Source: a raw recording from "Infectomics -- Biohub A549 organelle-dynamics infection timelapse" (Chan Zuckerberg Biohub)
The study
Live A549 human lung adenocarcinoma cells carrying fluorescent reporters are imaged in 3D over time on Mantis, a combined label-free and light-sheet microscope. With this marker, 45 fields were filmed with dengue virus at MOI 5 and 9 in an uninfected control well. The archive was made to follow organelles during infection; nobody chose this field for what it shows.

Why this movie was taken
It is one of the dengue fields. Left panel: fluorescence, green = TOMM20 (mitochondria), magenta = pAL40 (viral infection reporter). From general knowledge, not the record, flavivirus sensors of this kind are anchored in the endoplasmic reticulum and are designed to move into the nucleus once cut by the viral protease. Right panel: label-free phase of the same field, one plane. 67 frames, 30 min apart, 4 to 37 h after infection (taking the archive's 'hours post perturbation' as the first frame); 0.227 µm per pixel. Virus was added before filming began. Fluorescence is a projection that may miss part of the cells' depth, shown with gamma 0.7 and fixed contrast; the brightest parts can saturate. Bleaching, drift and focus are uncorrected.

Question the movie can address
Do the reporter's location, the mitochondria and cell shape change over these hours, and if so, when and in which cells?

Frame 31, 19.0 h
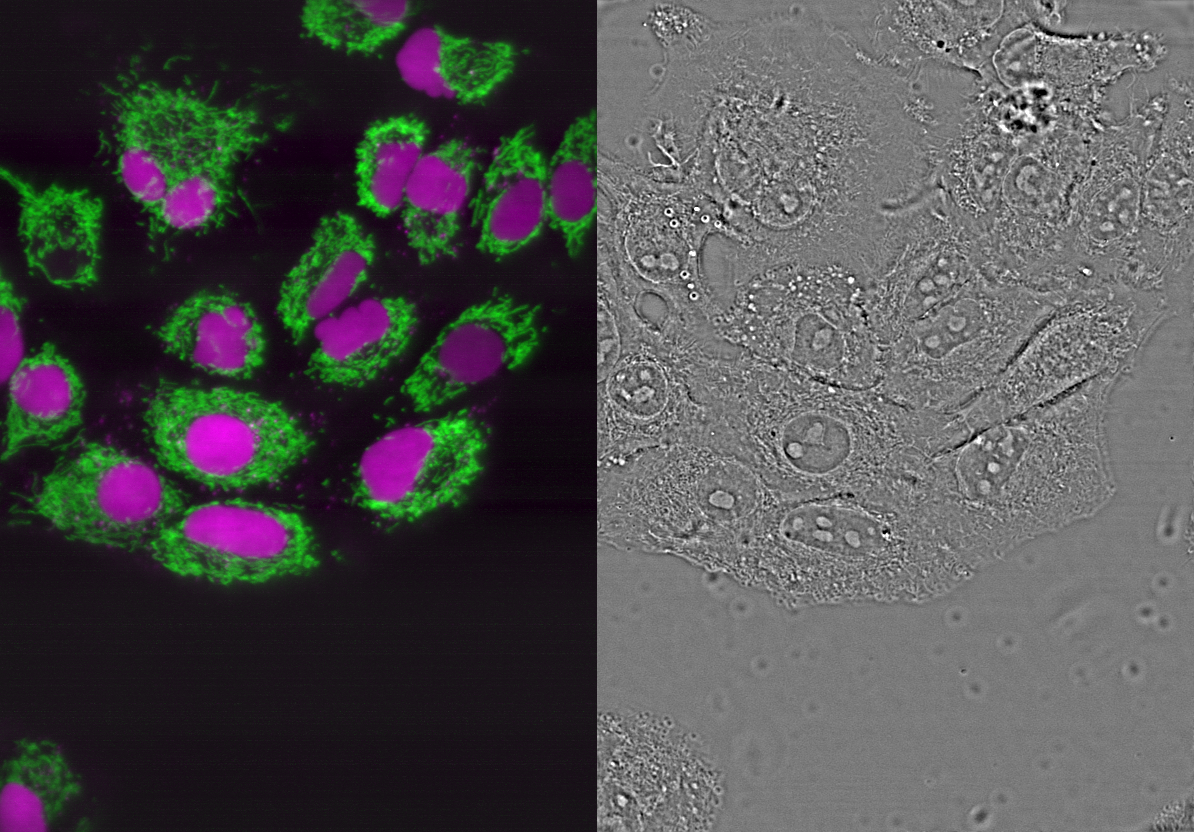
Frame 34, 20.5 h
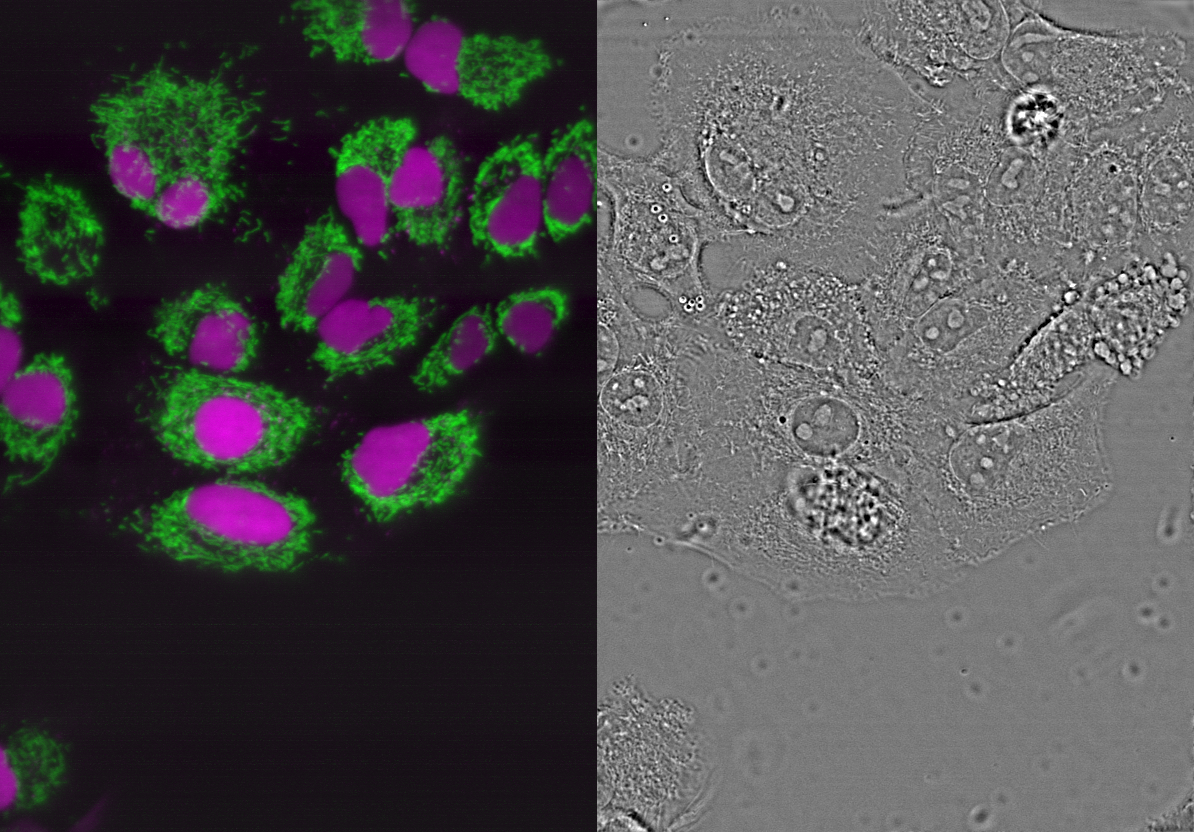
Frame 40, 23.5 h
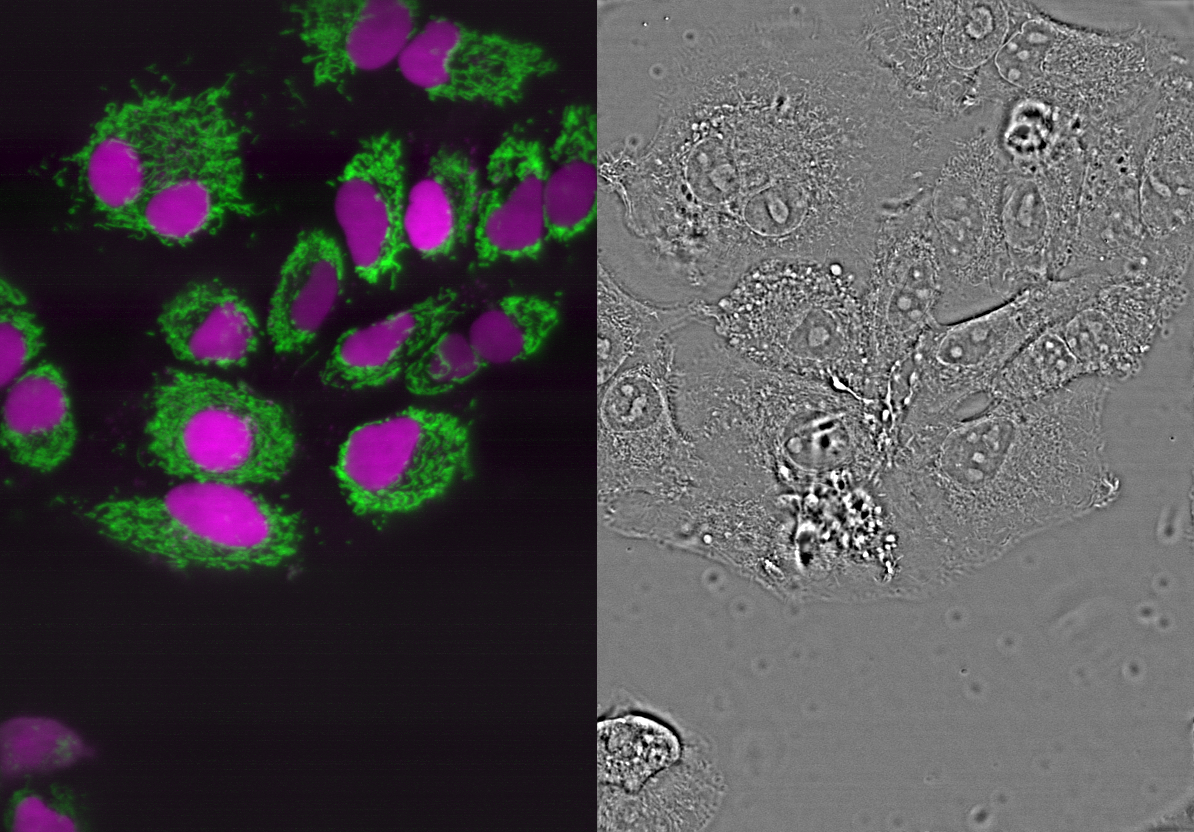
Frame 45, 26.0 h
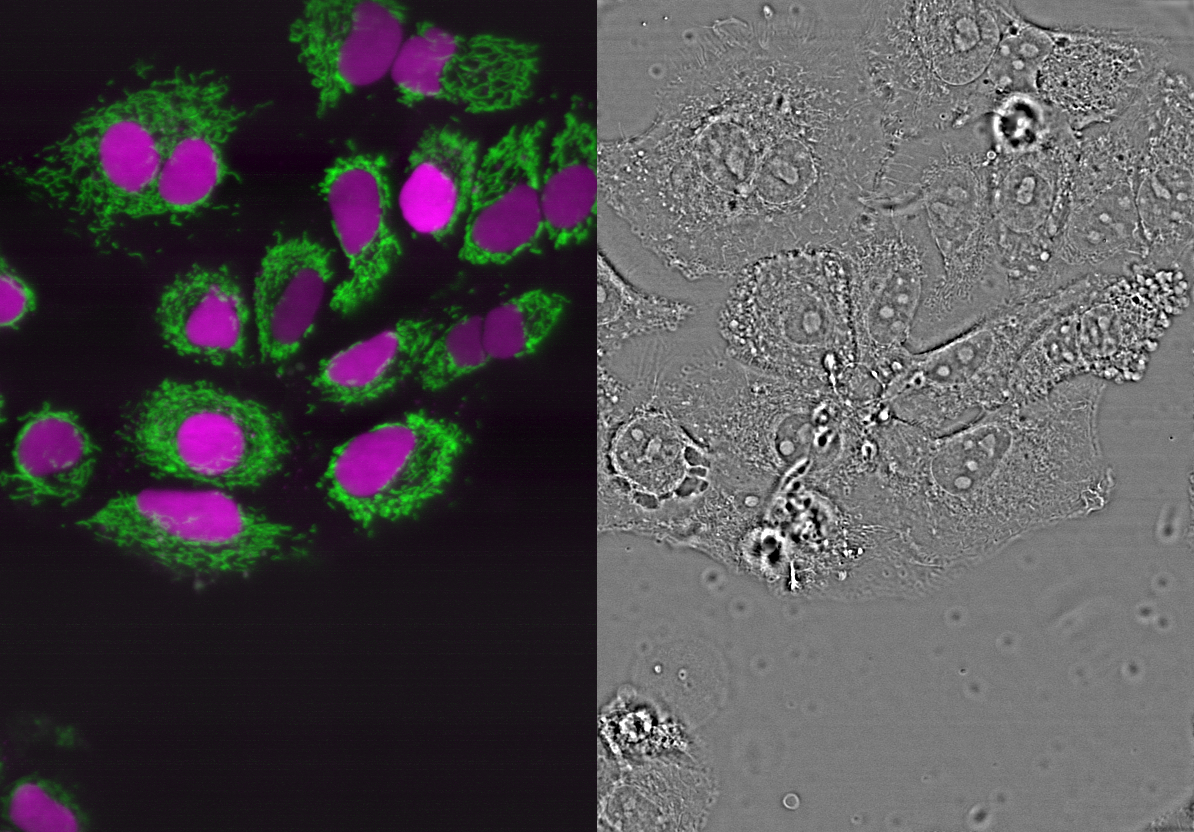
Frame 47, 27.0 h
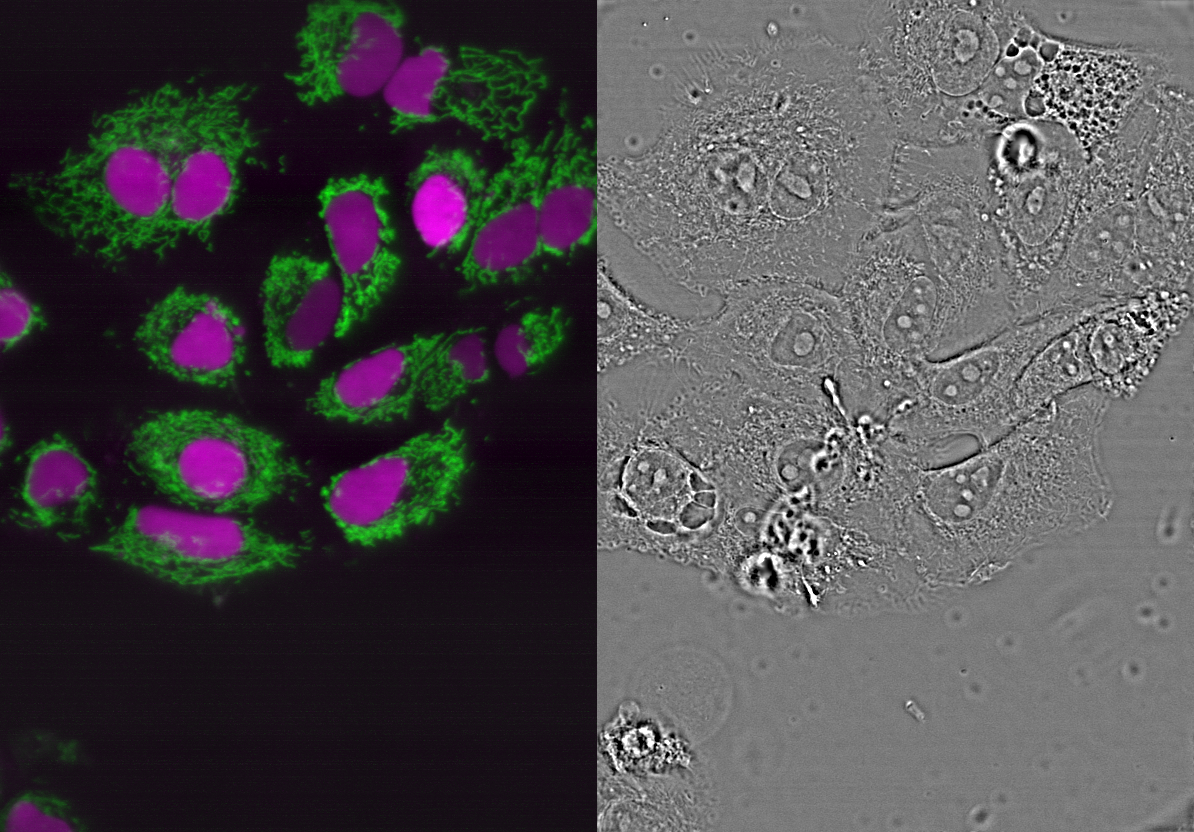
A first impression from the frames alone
The two strongly vacuolating cells appear to be sisters from one early reporter-positive mother. Seen: the cell beside the multinucleate one, among the first with nuclear pAL40, rounds at 17.5 h and has divided by 18.0 h. I follow one daughter upward to abut the upper-edge cell; it vacuolates from 26 h. The other stays in mid-field and vacuolates from about 32 h. They are separated, with different neighbours and about 6 h apart, and both swellings reverse at least partly. Inference: the tendency to vacuolate may be inherited, through viral load, time since infection or a shared organelle state, rather than caused by a local trigger such as debris uptake. Limits: this is one sister pair. A cell to the right also forms small compartments at 31 h, and the contracted left cell had clear perinuclear compartments at 25.5-29 h.

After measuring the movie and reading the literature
Two ballooning dengue cells are sisters; most aren't
In a dengue-infected dish, two cells that swell with clear bubbles do descend from one mother cell, but in four other sister pairs followed in three other wells only one sister clearly swelled, so the matching pair may be coincidence.

The comparison that would settle inheritance, sisters against matched non-sister neighbours over all 45 dengue fields, could not be run. The smaller count possible here goes against the idea: of five sister pairs with at least one strongly vacuolated cell, one is concordant.

Late in dengue infection some A549 cells fill with clear compartments, which often shrink again. The first reader saw that two such cells seemed to be sisters and proposed an inherited tendency.

The lineage is right. The large-nucleus cell beside the multinucleate cell rounds at 17.5 h and is two cells at 18.0 h, and both daughters are followed to vacuolation. Neither mother nor newborn daughters show vacuoles, so none were visibly handed down. The upper daughter vacuolates from 26 h, largely collapses by 31 h and swells again from 33.5 h. The lower starts at 31-31.5 h; its phase texture rises from 21-27 to 38-47. A third strongly vacuolated cell belongs to another lineage.

Vacuolation recurs in three of three other dengue fields and was not recognised in sampled frames of two control fields from one well, though my automatic score could not separate them. In those dengue fields four scoreable pairs are all discordant: one in B2, two in B3 and one in B4. The B3 pairs are clearest (texture 51 against 36, 59 against 36); B4 is moderate (47-49 against 35-40), and B2 rests on images. A further B2 pair could not be scored and might be concordant. One matching pair arises by chance in this field about one time in ten, one in three if mild cells count.

Weak inheritance remains possible: the sisters here are 5.5 h apart, and a discordant sister may respond after filming. Debris may contribute, since both sisters lay near dead cells, but two neighbours touching debris showed no clear compartments and the left cell vacuolated without visible debris. Reporter brightness does not explain it: the sisters are mid-range and near-dark cells vacuolate. Single-plane phase could hide vacuoles in a sister, inflating discordance; the projected mitochondria were not a reliable check.

Nearest work is A549 under a toxin, where sisters share vacuoles passed through mitosis (PMC6039982). Viral vacuolization is known for Zika in myoblasts (PMC7508361) and dengue in monocytes (PMC8121593). Seen: one true sister pair and four discordant pairs. Untested: cause, vacuole identity, viral load. Four of 45 dengue fields were examined, by eye and not blind.

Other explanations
Weak inherited tendency (about 0.2): 5 pairs cannot exclude it. The stagger here is about 5.5 h, so a discordant sister could still respond after filming ends. The two sisters' nuclear pAL40 matches (0.34, 0.35 at 26 h; only 10% of random pairs are within 0.01), but the mildly discordant right-hand pair match too (0.28, 0.28).
Strong inheritance (under 0.05): 4 of 5 pairs against it.
Local debris trigger (about 0.1 as main cause): the upper sister touches a dead-cell ball from about 18 h and a cell died near the lower at 29 h, two hours before onset, so this pair cannot exclude it; a B4 cell death also coincides with vacuolation nearby. Against: the dim cell carrying the later debris and the bright cell touching the ball showed no clear compartments, and the left vacuolated cell had no visible debris attached at onset.
Reporter or TOMM20 overexpression: unlikely, near-dark B2 and B3 cells vacuolate and the sisters' reporter is mid-range (0.25-0.73).
Light or culture stress: not seen in 2 control fields, but one well only.
Imaging: phase is one plane, so vacuoles out of focus could be missed and create false discordance. The fluorescence projection does not manufacture the vacuoles, which are seen in phase. It supports one discordance: in the B3 lower pair TOMM20-covered area fell 0.31 to 0.15 in the vacuolated sister against 0.37 to 0.28 in the other by 29.5 h; but the other also fell to 0.15 by 32.5 h, and the same score missed this field's lower sister (0.33 to 0.39), so it is not a validated test. Projection could cause a tracking swap where nuclei overlap; unlikely here.

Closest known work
PMC6039982 (opened), nearest: A549 cells under yessotoxin; vacuoles passed physically from mother to daughters, and sisters tend to die the same way (12 AA, 11 NN, 2 mixed at 200 nM). Same: cell line, sister-resolved vacuoles. Differs: toxin; vacuoles precede division, whereas here they arise 8-13.5 h after it. Left as new: only a small sister comparison of dengue vacuolation, mostly discordant.
PMC7508361 (opened, vacuole passages): Zika gives paraptosis-like vacuolization in human myoblasts; cites Monel 2017 (PMC5470047, not opened). No lineage in the passages read.
PMC8121593 (opened, passages): dengue coculture raises vacuolated monocytes at 24 h (82.5% against 24.1% mock), associated with TNF-alpha. Different cells; no lineage in the passages read.
PMC9640912 (opened, passages): protease-released reporter in dengue-infected single cells; keyword search returned no passage on vacuoles or daughter cells.
PMC9267113 (abstract only): drug-induced vacuolation in A549.

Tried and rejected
Measurements that went against this reading or failed: (a) field-wide dark-pixel area does not separate infection from control (dengue 0.8-4.5%, control 2.1-3.8%), so absence in controls rests on the eye; (b) B2 upper-right SD is weak and reverses (57 against 44 at 31.5 h, 35 against 47 at 34.5 h), so that pair rests on images; (c) B3 dim pair narrows (48 against 43 at 32.5 h) and the upper sister has a few small dark spots at 37 h; (d) B4 left sister rises mildly (SD about 33 to 40, dark 4.6 to 9.7%) without clear compartments, and the nuclei merge in segmentation at 18.5-20 h; (e) TOMM20 coverage missed a visible case.
Not scored: B2 lower-left pair (born about 10 h), elongated vacuoles perhaps in one daughter, later between both, possibly a second concordant pair; left cell of this field, whose likely sister divided again about 24 h at the edge; other B2, B3 and B4 vacuolating cells without a visible division. A3 not opened.

